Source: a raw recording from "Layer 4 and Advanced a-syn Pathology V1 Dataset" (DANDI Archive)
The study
Alpha-synuclein preformed fibrils, which seed Lewy-like aggregates, were injected into mouse primary visual cortex (V1). Neuronal calcium was then imaged in vivo, in layer 4 (Scnn1a-Cre:GCaMP8s mice, 3-6 months later) and at an advanced stage (Thy1-jRGECO1a mice, 11-13 months later).

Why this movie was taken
It is one of many recordings made to follow activity in V1; nobody chose it for what it shows. It is a spontaneous run in live Thy1-jRGECO1a mouse 1215, 12 months after injection; the file does not say whether fibrils or control. Two-photon imaging shows jRGECO1a, a red calcium indicator in excitatory neurons that brightens when they fire; it does not label aggregates. Left: fluorescence, fixed contrast. Right: same field, dF/F above each pixel's 30th percentile in this clip, black 0% to white +31%; fine speckle is noise, embossed edges are tissue motion. The clip covers 0-59.6 s in 150 frames, 0.4 s apart, each averaging 4 raw frames (10 Hz), an excerpt of 600 from 3000. Frames were rigidly aligned (shifts up to 6 px) and smoothed in space and time, so brief events are blurred. Bleaching is uncorrected. Scale and depth are not given; the view may be rotated or mirrored.

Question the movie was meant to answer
What spontaneous calcium activity, if any, occurs in this V1 field, where and when?

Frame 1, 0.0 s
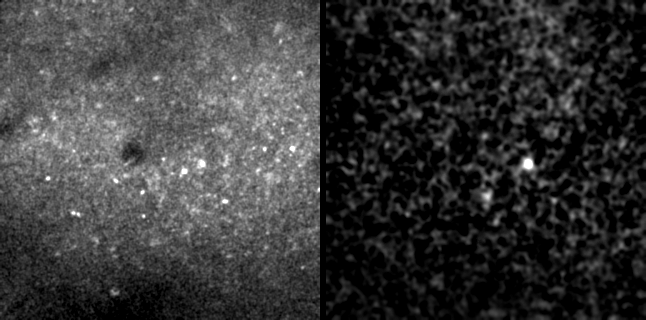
This is a patch of living mouse V1 in which excitatory neurons express jRGECO1a. When such a neuron fires, voltage-gated channels admit calcium, the indicator binds it and brightens, and the signal then fades over hundreds of milliseconds as pumps and buffers clear the calcium. Without a visual stimulus, recurrent cortical and thalamic input and the animal's behavioural state still drive firing, often sparsely. The recording asks which elements fire spontaneously in this 12-month animal, whose fibril or control status is unknown.

Dim, grainy fluorescence probably comes mostly from neuropil, the mesh of dendrites and axons. The round dark gap near the middle is probably a blood vessel, which carries no indicator. Few cell bodies stand out. Many small puncta are bright in raw fluorescence yet absent from dF/F, so they are not elevated above their own baselines; jRGECO1a is known to accumulate in lysosomes, and autofluorescent lipofuscin is another candidate. Neither would mark synuclein aggregates.

Activity is already sparse and local: one compact structure beside the vessel reaches the top of the dF/F range, at least 31% above baseline, while its equally bright neighbour does not. It is probably a small soma or a process in cross-section. A weaker spot nearby may also be active. No field-wide synchronous event is evident.

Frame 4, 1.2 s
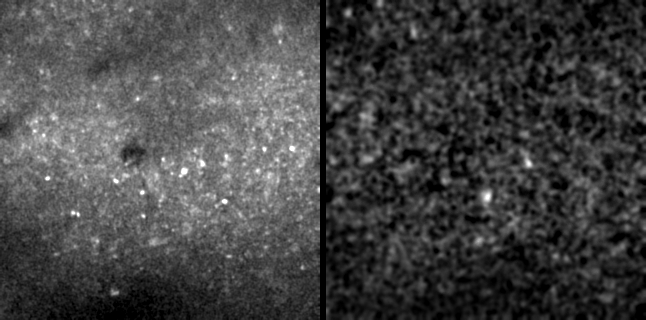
The two local signals part ways. The weaker element strengthens by 0.4-0.8 s and is still elevated at 1.2 s, which fits calcium entering through a short burst or several spikes and not yet being cleared. Its signal is slightly elongated and lies over dim tissue rather than a bright punctum, so it is probably a dendritic segment or part of a faint soma.

The compact structure stays at the dF/F ceiling through 0.8 s, then loses most of its signal by 1.2 s, while the equally bright neighbour and the surrounding pattern of puncta hold steady. A fall this quick is what clearance would give once firing stops: in anaesthetised Thy1-jRGECO1a mice the half-decay after visual responses averages only 0.11-0.18 s (PMC6181368). The element was therefore probably active at the start of the clip, although a small slip through focus of its own cannot be excluded.

A faint rise spreads across the whole field at 1.2 s. Neuropil activity is a plausible source, since the landmarks have not measurably moved, but one sample cannot settle it.

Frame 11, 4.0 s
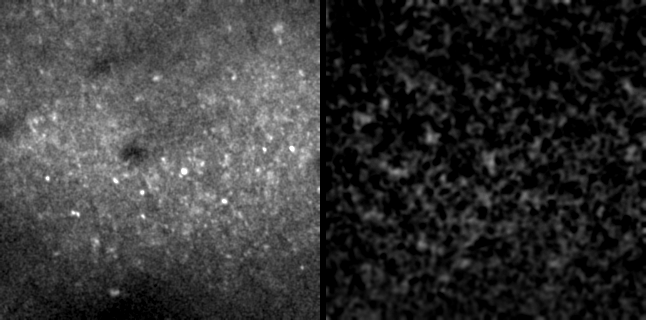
One element below the vessel probably fired several spikes or a short burst. Its jRGECO1a signal, rising since 0.4 s, fades gradually through 2.4 s and is gone by 3.2 s. That is longer than a single-spike transient usually lasts, so calcium probably kept entering before it was cleared. Its decline starts before the tissue visibly shifts, though the shift may have hastened its end.

A second small element below it brightens at 1.6 s and fades by 2.4 s. It may be another brief transient, perhaps in a related process, but nothing shows the two are connected.

Between 2.4 and 3.2 s the tissue appears to move in depth: the brightest punctum loses its side lobe and others dim. Brief spots elsewhere at 3.2 and 3.6 s are therefore uncertain. The diffuse elevation seen through 2.4 s falls to near baseline by 4.0 s; neuropil quieting and motion both remain possible. The compact structure has not recovered.

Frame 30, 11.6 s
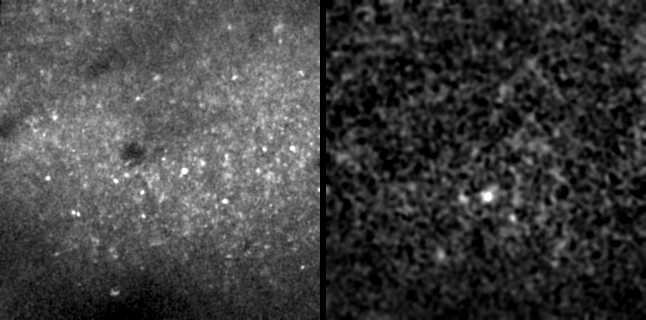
Spontaneous activity stays sparse, with different small elements taking turns, and two earlier ones fire again. Beside the vessel, on the side away from the brightest punctum, a compact element is raised from 7.6 to 9.2 s and back to baseline by 10.4 s, which fits calcium entry sustained by several spikes. A weaker neighbour fades by 9.2 s. The compact structure that was saturated at 0 s then rises again at 9.6-10.8 s and is gone by 11.6 s. The element below the vessel that fired at 0-2.4 s starts up at 10.0 s and climbs to the dF/F ceiling by 11.6 s, so calcium is probably still entering it. A slight tissue shift at 10.4-11.2 s could distort the weaker signals, but returns to the same two places make local firing more likely than chance slips through focus.

Before this, the diffuse signal dips below baseline twice, at 4.4-5.2 s and more deeply at 6.4-6.8 s, and is back by 7.6 s. The partial recovery between the dips is confined to the vessel's nearer side, while the side beyond it stays low. A change in excitation light would dim everything alike, so uneven neuropil activity is the better reading, though some tilt through focus is possible.

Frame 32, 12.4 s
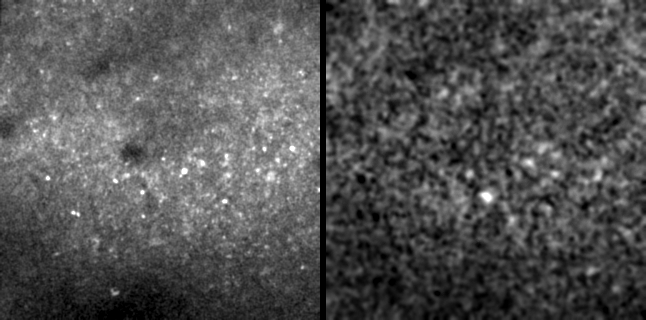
The element below the vessel keeps its calcium high: its jRGECO1a signal stays near the dF/F ceiling at 12.0-12.4 s, about 2 s after this response began and just past its peak. A single-spike transient would normally have faded, so this neuron or dendritic segment is probably still firing. Nearby puncta keep their brightness through the response, which favours real activity over a slip through focus. Its weaker neighbours fade.

A group of spots brightens at 12.4 s on the side away from the vessel, one of them at the place of the compact structure seen at 0 s. Each is only slightly above its surroundings, and several overlie raw puncta, so they are poor evidence for a co-active cluster.

Diffuse signal rises to its strongest level so far, about 9% above baseline and nearly even across the field. The vessel and puncta keep their pattern as it climbs, so a broad rise in neuropil activity, probably from shared input, is more plausible than a depth change, although out-of-focus light could add to it.

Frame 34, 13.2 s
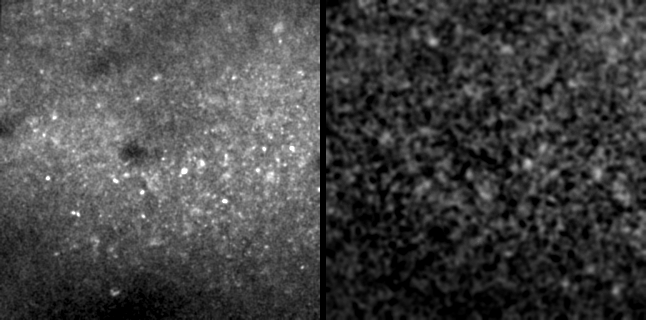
The element below the vessel probably stopped or slowed its firing, letting pumps and buffers clear its calcium. Its jRGECO1a signal drops from near the dF/F ceiling at 12.4 s to a smaller bright core at 12.8 s and a faint, broader patch by 13.2 s. This graded fall over about 0.8 s is slower than the indicator's own decay, so a few late spikes probably stretched it.

In the group away from the vessel, two spots do not fade in step with it: both stay bright or strengthen slightly at 12.8 s, then one fades while the other is weaker but still visible at 13.2 s. The persistent one lies where the compact structure flared at 0 s and 10 s, over its raw punctum, so a weak calcium rise is plausible, though focus could still contribute. A separate element far below the vessel also brightens at 12.8 s and is fading at 13.2 s, a tentative brief transient.

The diffuse elevation has eased but not ended, remaining several percent above baseline at 13.2 s, so much of the neuropil has probably not yet quietened.

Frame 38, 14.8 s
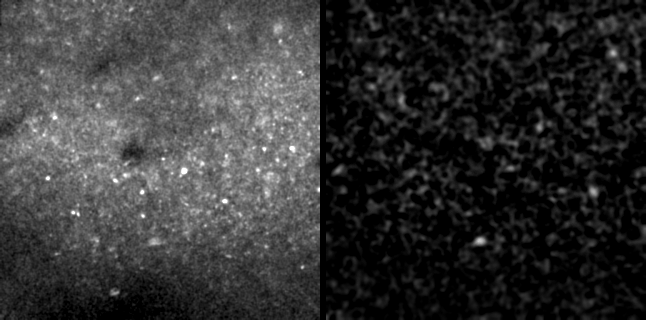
One small element well below the vessel probably fires repeatedly. Its jRGECO1a signal appears at 13.6 s with a short oblique tail, becomes a brighter compact spot by 14.0 s and remains high through 14.8 s, so calcium is probably still entering a dendritic segment or small soma. It overlies a dim, elongated patch that brightens in raw fluorescence, at the place of a weak transient at 1.6 s. It persists while the diffuse signal falls and nearby puncta keep their brightness, favouring local activity over motion or a shared intensity change.

Other elements take brief turns. One far below the vessel, already active at 8.4-8.8 s, and another well above the vessel are bright at 13.6-14.0 s and gone by 14.8 s, as a third near the field's far upper side peaks at 14.4 s. This sequence fits sparse, non-synchronous firing.

The persistent spot left at 13.2 s fades together with its raw punctum; calcium clearance and a slip out of focus would look alike there. Diffuse signal drops to near baseline by 14.8 s with no measurable change in the surrounding puncta, so neuropil quieting is the more likely cause.

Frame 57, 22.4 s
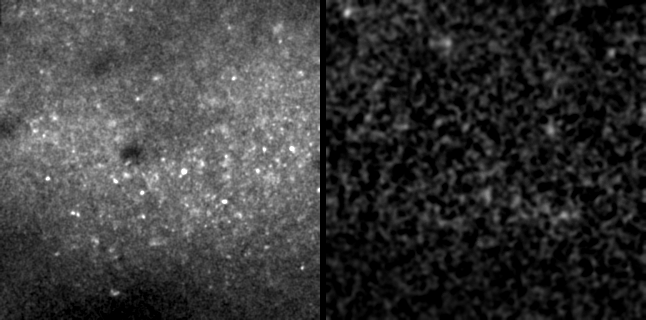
Small elements keep taking turns while the diffuse signal falls and returns. The one well below the vessel peaks at about 15.6 s and is back to baseline soon after 16.0 s, nearly 2.5 s after onset, consistent with prolonged calcium entry followed by clearance. Another, far from the vessel, is stronger at 16.0 s than at 14.8 s and gone by 17.2 s. Both stand out while most surrounding tissue falls below baseline, which favours local activity.

The element beside the vessel that fired at 7.6-9.2 s responds again, more weakly, at 19.6-20.8 s. The one well below the vessel fires again at 21.6-22.0 s, rising and clearing within about 1 s in a dim field, as expected of a shorter burst.

Diffuse jRGECO1a signal rises broadly at 18.4 s, most strongly above the vessel and on its nearer side. By 20.0 s it is concentrated on the opposite side, and by 21.2 s it has largely subsided. Successive neuropil activation fits this uneven pattern better than a change in light would, but tissue tilting is possible and a travelling wave is not established. A weaker rise and a few spots at 22.4 s remain uncertain.

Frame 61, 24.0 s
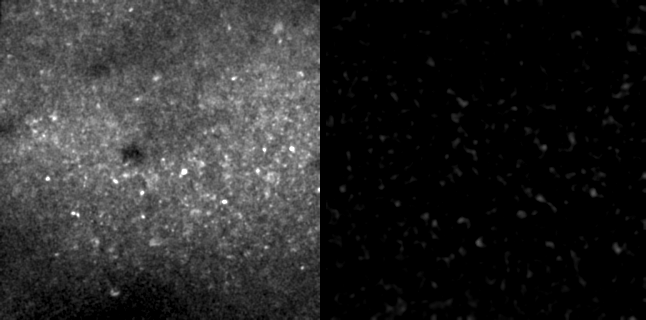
Two small elements probably fire briefly as the diffuse signal collapses around them. On the upper side of the vessel, one gathers into a compact spot by 23.2 s, weakens at 23.6 s and is gone by 24.0 s, a rise and fall that fits a short calcium transient. The element well below the vessel, which cleared its calcium after 22.0 s, is raised again at 23.2-23.6 s and only faint by 24.0 s. This response is weaker, about 12-15% above its surroundings, but it stands out while they are already falling, which favours renewed local calcium entry. The spots present at 22.4 s near the field's upper edge mostly fade by 23.6 s, so they remain ambiguous.

The weak field-wide elevation holds through 23.2 s, then falls in about 0.8 s until most tissue lies below baseline. The pattern of puncta and the vessel does not measurably change in this step, so a depth shift has little support. Neuropil quieting is plausible, but the fall is nearly even across the field and the bright puncta may dim slightly too, so absorption or excitation light could contribute. The drop therefore cannot be read as a coordinated population silence.

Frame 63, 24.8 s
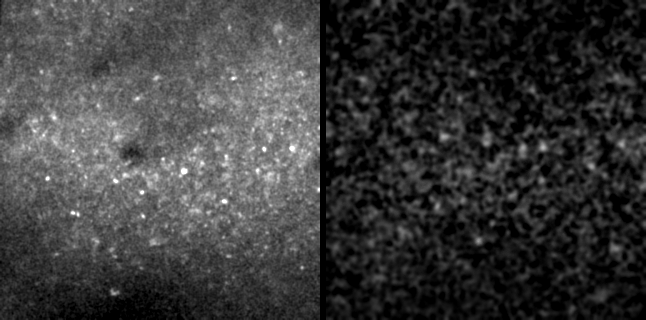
Diffuse neuropil signal recovers from the dip at 24.0 s, but no neuron or process gives a convincing new calcium transient. The return is slight at 24.4 s, then broad by 24.8 s, strongest in the tissue around and beyond the vessel and weaker toward the upper edge. Renewed input to many fine dendrites and axons could raise jRGECO1a signal this way. However, the tissue starts to shift slightly between 24.4 and 24.8 s, so motion may add to the rise. The dip itself came before this shift and is not explained by it.

Several weak spots emerge together near the vessel and far beyond it at 24.8 s. Some overlie raw patches or puncta that change in the same step, so these are not good evidence of co-active neurons. The element well below the vessel stays faintly elevated throughout, at a level similar to 23.2 s. Because jRGECO1a decays within a fraction of a second, low-rate firing is a likelier cause than slow clearance, though focus could also sustain it.

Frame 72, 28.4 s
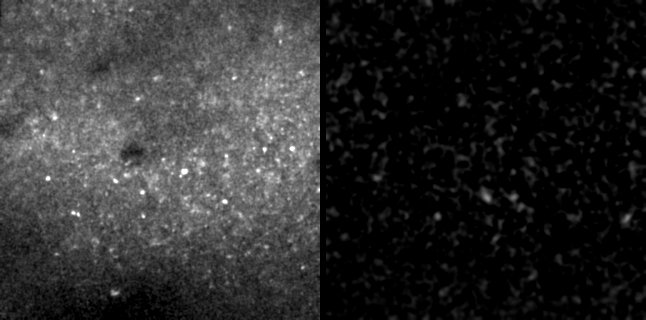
One small element far from the vessel probably fires twice. Its jRGECO1a signal is raised at 25.6-26.0 s, gone by 26.4 s, and returns in the same place at 28.0-28.4 s, as expected if calcium enters, is cleared and enters again. Both responses are modest, and it does not overlie a bright punctum, but repeated passage through focus could mimic this. A stronger spot above it at 25.2-25.6 s does sit on a punctum and leaves a dark-and-bright edge by 26.0 s, as the tissue shifts slightly, so motion is likelier there.

The element well below the vessel has returned to baseline by 25.6 s. Two spots nearer the vessel at 26.4 s are too brief to interpret firmly. Diffuse signal persists through 27.2 s, then falls below baseline across most tissue by 28.4 s. The element just below the vessel, active at 0-2.4 and 10.0-12.8 s, stands out in that dim field at 28.0-28.4 s with a weaker neighbour, so it has probably fired a third time. A small sideways shift accompanies the fall, but such a shift would not by itself darken the whole field, so neuropil quieting or a change in light or blood absorption remains possible.

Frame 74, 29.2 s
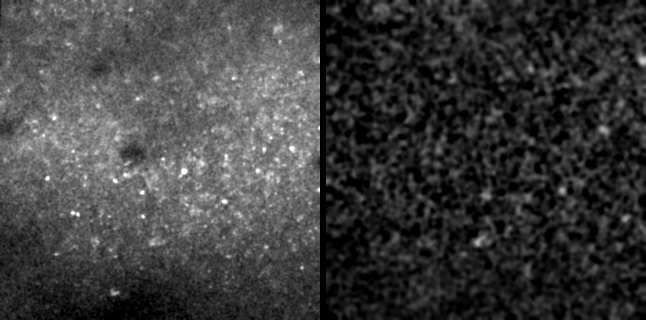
Diffuse jRGECO1a signal recovers across nearly the whole field, partly by 28.8 s and more evenly by 29.2 s. Renewed input to neuropil could do this, but the vessel gap becomes rounder and some puncta dim or change shape at 29.2 s, so a depth change is at least as likely, as in the recovery at 24.4-24.8 s.

The far element that had brightened a second time stays raised at 28.8 s and is weaker by 29.2 s, which fits calcium being cleared after a short burst. The element below and beyond the vessel fades by 28.8 s, though a faint signal remains, and its weaker neighbour sinks into the diffuse signal.

A patch well below the vessel brightens at 29.2 s in both raw fluorescence and dF/F. It may be a dendritic segment or faint soma beginning to fire, but it appears with the shift. Of two small spots beyond the vessel, one is already faintly visible at 28.8 s, so it is slightly better evidence of calcium entry. A spot at the field's edge strengthens throughout, but tissue entering the view could explain it.

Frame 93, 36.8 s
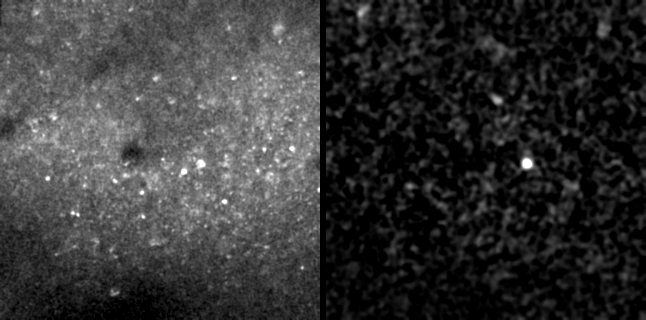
Spontaneous firing remains sparse, with small elements taking turns rather than the population firing together. The strongest case is well below the vessel, where the patch that brightened weakly at 29.2 s, then faded, reaches the dF/F ceiling at 31.6 s and peaks at 32.0 s. It is still bright at 32.8 s, though the field around it has dimmed, and gone by 34.4 s. It probably fired several spikes before clearing its calcium, and it is the element active at 13.6-16.0 and 22.0 s.

The compact element beside the brightest punctum, the one seen at 0 s, climbs from 30.0 s to a peak at 30.8-31.2 s, fades, then saturates at 36.8 s. Its returns to one place while its neighbour stays steady favour activity over focus. The far element that fired at 25.6 and 28.0-28.4 s responds again at 30.4-30.8 s. Another far element peaks twice, at 34.0 and 35.6 s, and is gone by 36.8 s. Two neighbouring spots below the vessel also brighten at 35.6 s within a diffuse halo, perhaps related processes.

Diffuse signal swings up and down while the puncta keep their pattern, so neuropil activity is more likely than motion.

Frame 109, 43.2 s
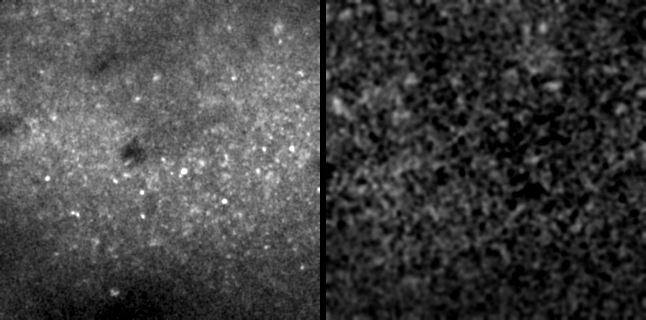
The compact element beside the steadily bright punctum probably stops its strong firing and clears its calcium. Its jRGECO1a signal peaks at 37.2 s, is weak by 38.0 s and lost at 38.8 s. It is raised again at 39.6-40.0 s, against an unusually dim field, perhaps from a few more spikes. By 43.2 s it has nearly vanished from raw fluorescence while its neighbour stays bright, which suggests that its resting signal is low and that much of its brightness comes from calcium.

Other elements take brief turns. One above and beyond the vessel flares at 36.8-37.6 s, overlapping the compact element. The element below the vessel that fired at 0, 12 and 28 s rises as they fade, at 37.6-38.0 s, and is gone by 38.8 s. One beside the vessel is raised from 41.6 to 42.8 s and gone by 43.2 s. The last two do not coincide with each other.

Diffuse signal falls to its lowest since 28.4 s at 40.0 s, then rises broadly by 43.2 s, most clearly on the vessel's nearer side. That uneven return fits renewed neuropil input, although a slight shift near 42 s leaves motion as a partial rival.

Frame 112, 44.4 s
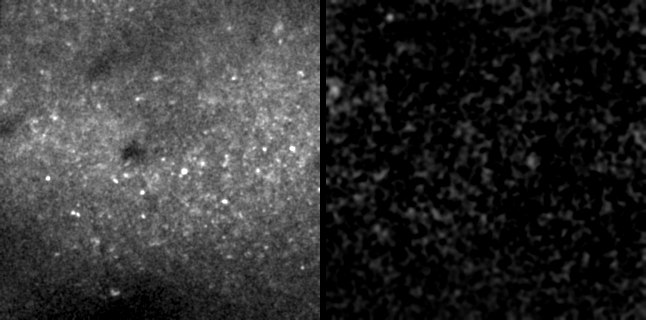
One small element just beyond the brightest punctum may be firing while the diffuse signal around it collapses. Its jRGECO1a signal is absent at 43.2 s, appears at 43.6 s, is about as strong at 44.0 s and weaker by 44.4 s. That could be calcium entering a small soma or dendritic segment through a few spikes, but the signal is broad and only slightly above its surroundings. Its centre lies slightly to one side of the compact element that fired at 37 s, so it may be a neighbouring process or part of the same cell. The surrounding puncta change pattern measurably at about this time, so a slip into focus could contribute.

Diffuse signal holds through 43.6 s, then falls across nearly the whole field within 0.8 s. Neuropil quieting is possible, but the small shift in tissue at this time means that motion competes.

Two spots above the vessel at 43.6 s are gone by 44.0 s, too brief to read firmly. The signal at the field's edge persists but its centre shifts, so tissue sliding into view is a likelier explanation than sustained firing.

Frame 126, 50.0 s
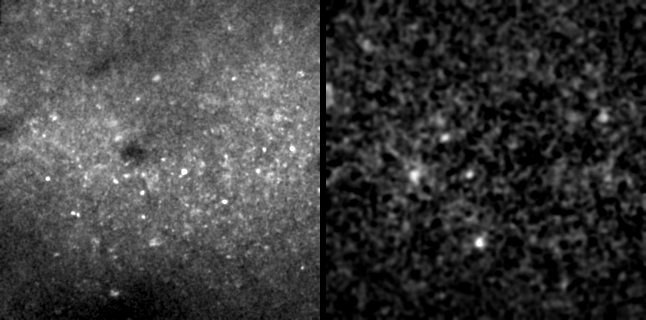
Several small elements around and below the vessel probably fire close together at 50.0 s, the nearest this clip has come to grouped activity. The strongest is the element well below the vessel, active at 13.6-16.0, 22.0 and 31.6 s: it starts at 49.6 s and brightens in raw fluorescence. By 50.0 s it is joined by one with a diffuse halo, as expected if calcium rises in a soma or dendrite and in nearby processes, one beside the vessel, one just below it and one far from it. None was clearly raised at 49.2 s. The pattern of surrounding puncta does not measurably change in this step, so near-coincident local firing is likelier than a shared move into focus.

Before this, an element far below the vessel fires for longer. It rises at 48.4 s, stays high through 49.6 s and is nearly gone at 50.0 s, in the place that flared at 8.8 and 13.6 s, so it too recurs. A smaller element flashes at 48.4-48.8 s.

Diffuse signal falls to its lowest of the clip at 45.6-46.0 s, about 8% below baseline, and jumps back by 46.8 s. It dips again at 47.6 s and rises by 48.4 s. Neuropil input is a plausible driver; shared light changes are not excluded.

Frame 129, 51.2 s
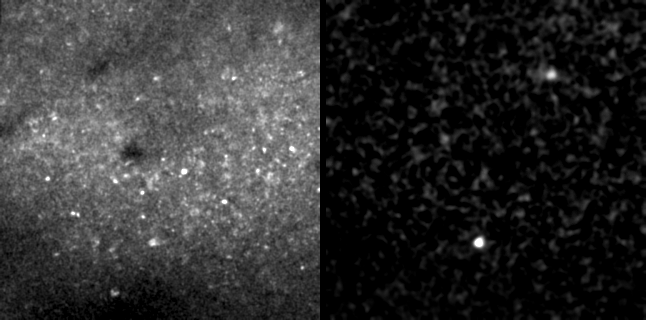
The element well below the vessel probably keeps firing while its neighbours clear their calcium. Its jRGECO1a signal rises from 50.0 s and stays at the dF/F ceiling through 51.2 s, as surrounding tissue darkens, so calcium entry is likelier than a shared intensity change.

The other elements raised at 50.0 s separate in time. The haloed one is weaker by 50.4 s and merges into background by 50.8 s. The one beside the vessel gains a short, thin tail at 50.4-50.8 s, perhaps calcium in an attached dendrite, and nearly vanishes by 51.2 s. One far from the vessel peaks at 50.4 s, then fades. This staggering fits overlapping local transients better than a single synchronous burst.

Another element on the upper, far side appears at 50.8 s and strengthens by 51.2 s, as the far one declines. A faint curved streak seems to join the two at 50.8 s, so they may lie along one process or on two connected ones, but the streak is barely above noise. In raw fluorescence this element brightens as a small ring-like patch, perhaps a soma with a dim nucleus. Puncta keep their pattern while the diffuse signal falls, so neuropil quieting is favoured over depth motion.

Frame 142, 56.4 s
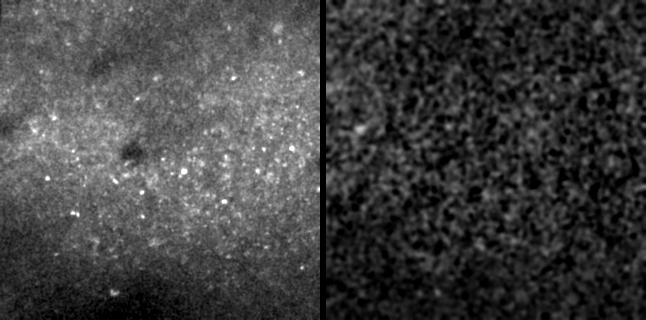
Spontaneous firing continues as separate local bursts. The element well below the vessel holds its calcium high through 52.0 s, about 2 s after onset, then is back to baseline by 52.8 s. It starts again at 54.0 s, peaks at 54.4-54.8 s with a smaller spot beside it, and both are gone by 55.6 s. It probably fired, cleared its calcium and fired again; the companion could be an attached process or a neighbouring cell's.

Other elements take the intervening turns, and two are repeat performers. The one just below the vessel that joined the 50.0 s group is raised from 52.8 to 54.0 s, strongest at 53.6 s, and gone by 54.8 s. One at the vessel's upper edge flashes at 54.0-54.4 s. The element beside the vessel, on the side away from the brightest punctum, last active at 8 and 20 s, is strong at 55.6 s in both raw fluorescence and dF/F while the field is dim, favouring a local calcium transient. It is gone by 56.4 s.

Diffuse signal rises by 54.8 s, falls, then recovers broadly at 56.4 s. The landmarks stay put, so neuropil input is the more likely cause, but changes in light or out-of-focus signal are not excluded.

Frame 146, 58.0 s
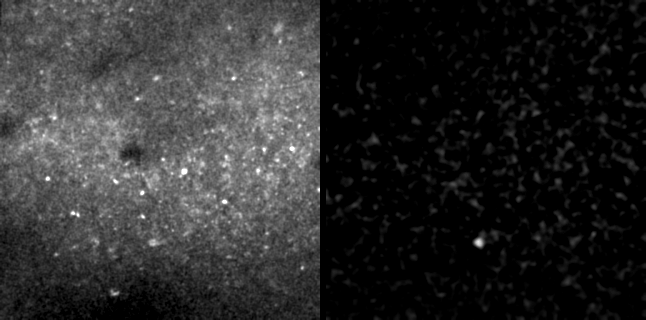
The element well below the vessel probably fires another burst, about 2.4 s after its last one peaked. Its jRGECO1a signal is absent at 56.4 s, compact and bright by 56.8 s, at the dF/F ceiling through 57.2-57.6 s, and slightly weaker at 58.0 s. Calcium entry probably continued through several spikes and is now beginning to lose ground to clearance. It lies on a raw patch that brightens with it, nearby puncta hold steady, and the signal strengthens while its surroundings dim, which favours local activity over a shared intensity change.

A smaller element near the field edge, on the vessel's nearer side, is raised at 56.4-56.8 s and nearly gone by 57.2 s, possibly a brief transient.

Diffuse signal peaks at 56.8 s, about 6-8% above baseline across the field, then falls in steps below baseline across most tissue by 58.0 s. The puncta and vessel show no measurable change in pattern across this fall, so neuropil quieting is favoured over depth motion, although absorption or excitation changes could contribute.

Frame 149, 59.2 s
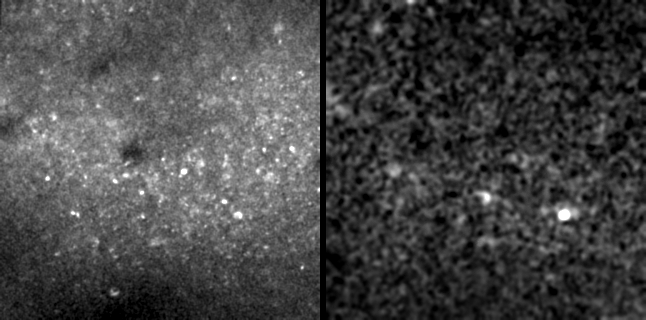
An element not seen firing earlier in the clip probably starts strongly as the one well below the vessel clears its calcium. The older response, high since 56.8 s, falls sharply by 58.4 s and leaves only a faint, broader patch, as expected once firing stops and clearance dominates.

The new jRGECO1a signal lies farther from the vessel than the brightest punctum, beside a different steady punctum. It is weakly present at 58.4 s, when the field is darkest, and is at the dF/F ceiling by 58.8-59.2 s with a faint halo. It also appears as a bright spot in raw fluorescence while its neighbour barely changes, which favours local calcium entry over a shared intensity change. It is broader than most puncta, so it could be a small soma.

Between it and the vessel, the element that fired at 0, 12, 28 and 38 s strengthens from 58.8 to 59.2 s in a hooked shape, perhaps an active dendritic segment. Diffuse signal recovers first on the lower side, while the upper side is still below baseline, then broadly by 59.2 s. That uneven return is more like neuropil activity than a shared light change, but a slight tilt in focus is possible.

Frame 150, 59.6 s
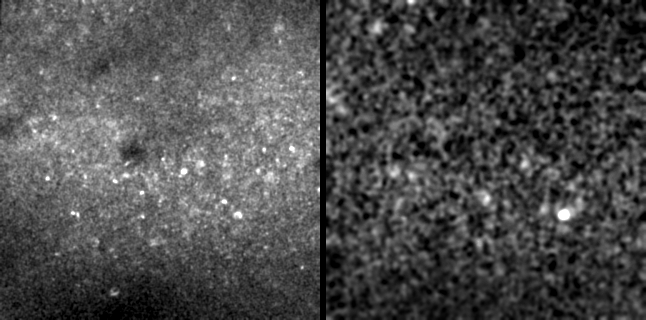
The new element probably keeps firing as the clip ends: its jRGECO1a signal stays at the dF/F ceiling at 59.6 s, at least 0.8 s after reaching it, and its raw spot remains bright. Calcium entry is still matching or outpacing clearance, although continued presence in the focal plane would look similar.

The hooked element between it and the vessel has probably passed its peak. Its signal loses the hook and shrinks to a weaker spot, as expected if calcium is clearing from a short dendritic segment.

Beside the brightest punctum, a faint element rises in both raw fluorescence and dF/F, at the place of the compact element that fired at 0, 10, 31 and 37 s. It may be starting again. Across the vessel, a small spot strengthens beside one already raised. Each has only one clear sample, and this last frame is noisier than the others, so both are tentative. Diffuse signal is raised about as strongly as at its earlier peaks, which fits renewed neuropil activity, and the field ends with separate local signals rather than a synchronous burst.

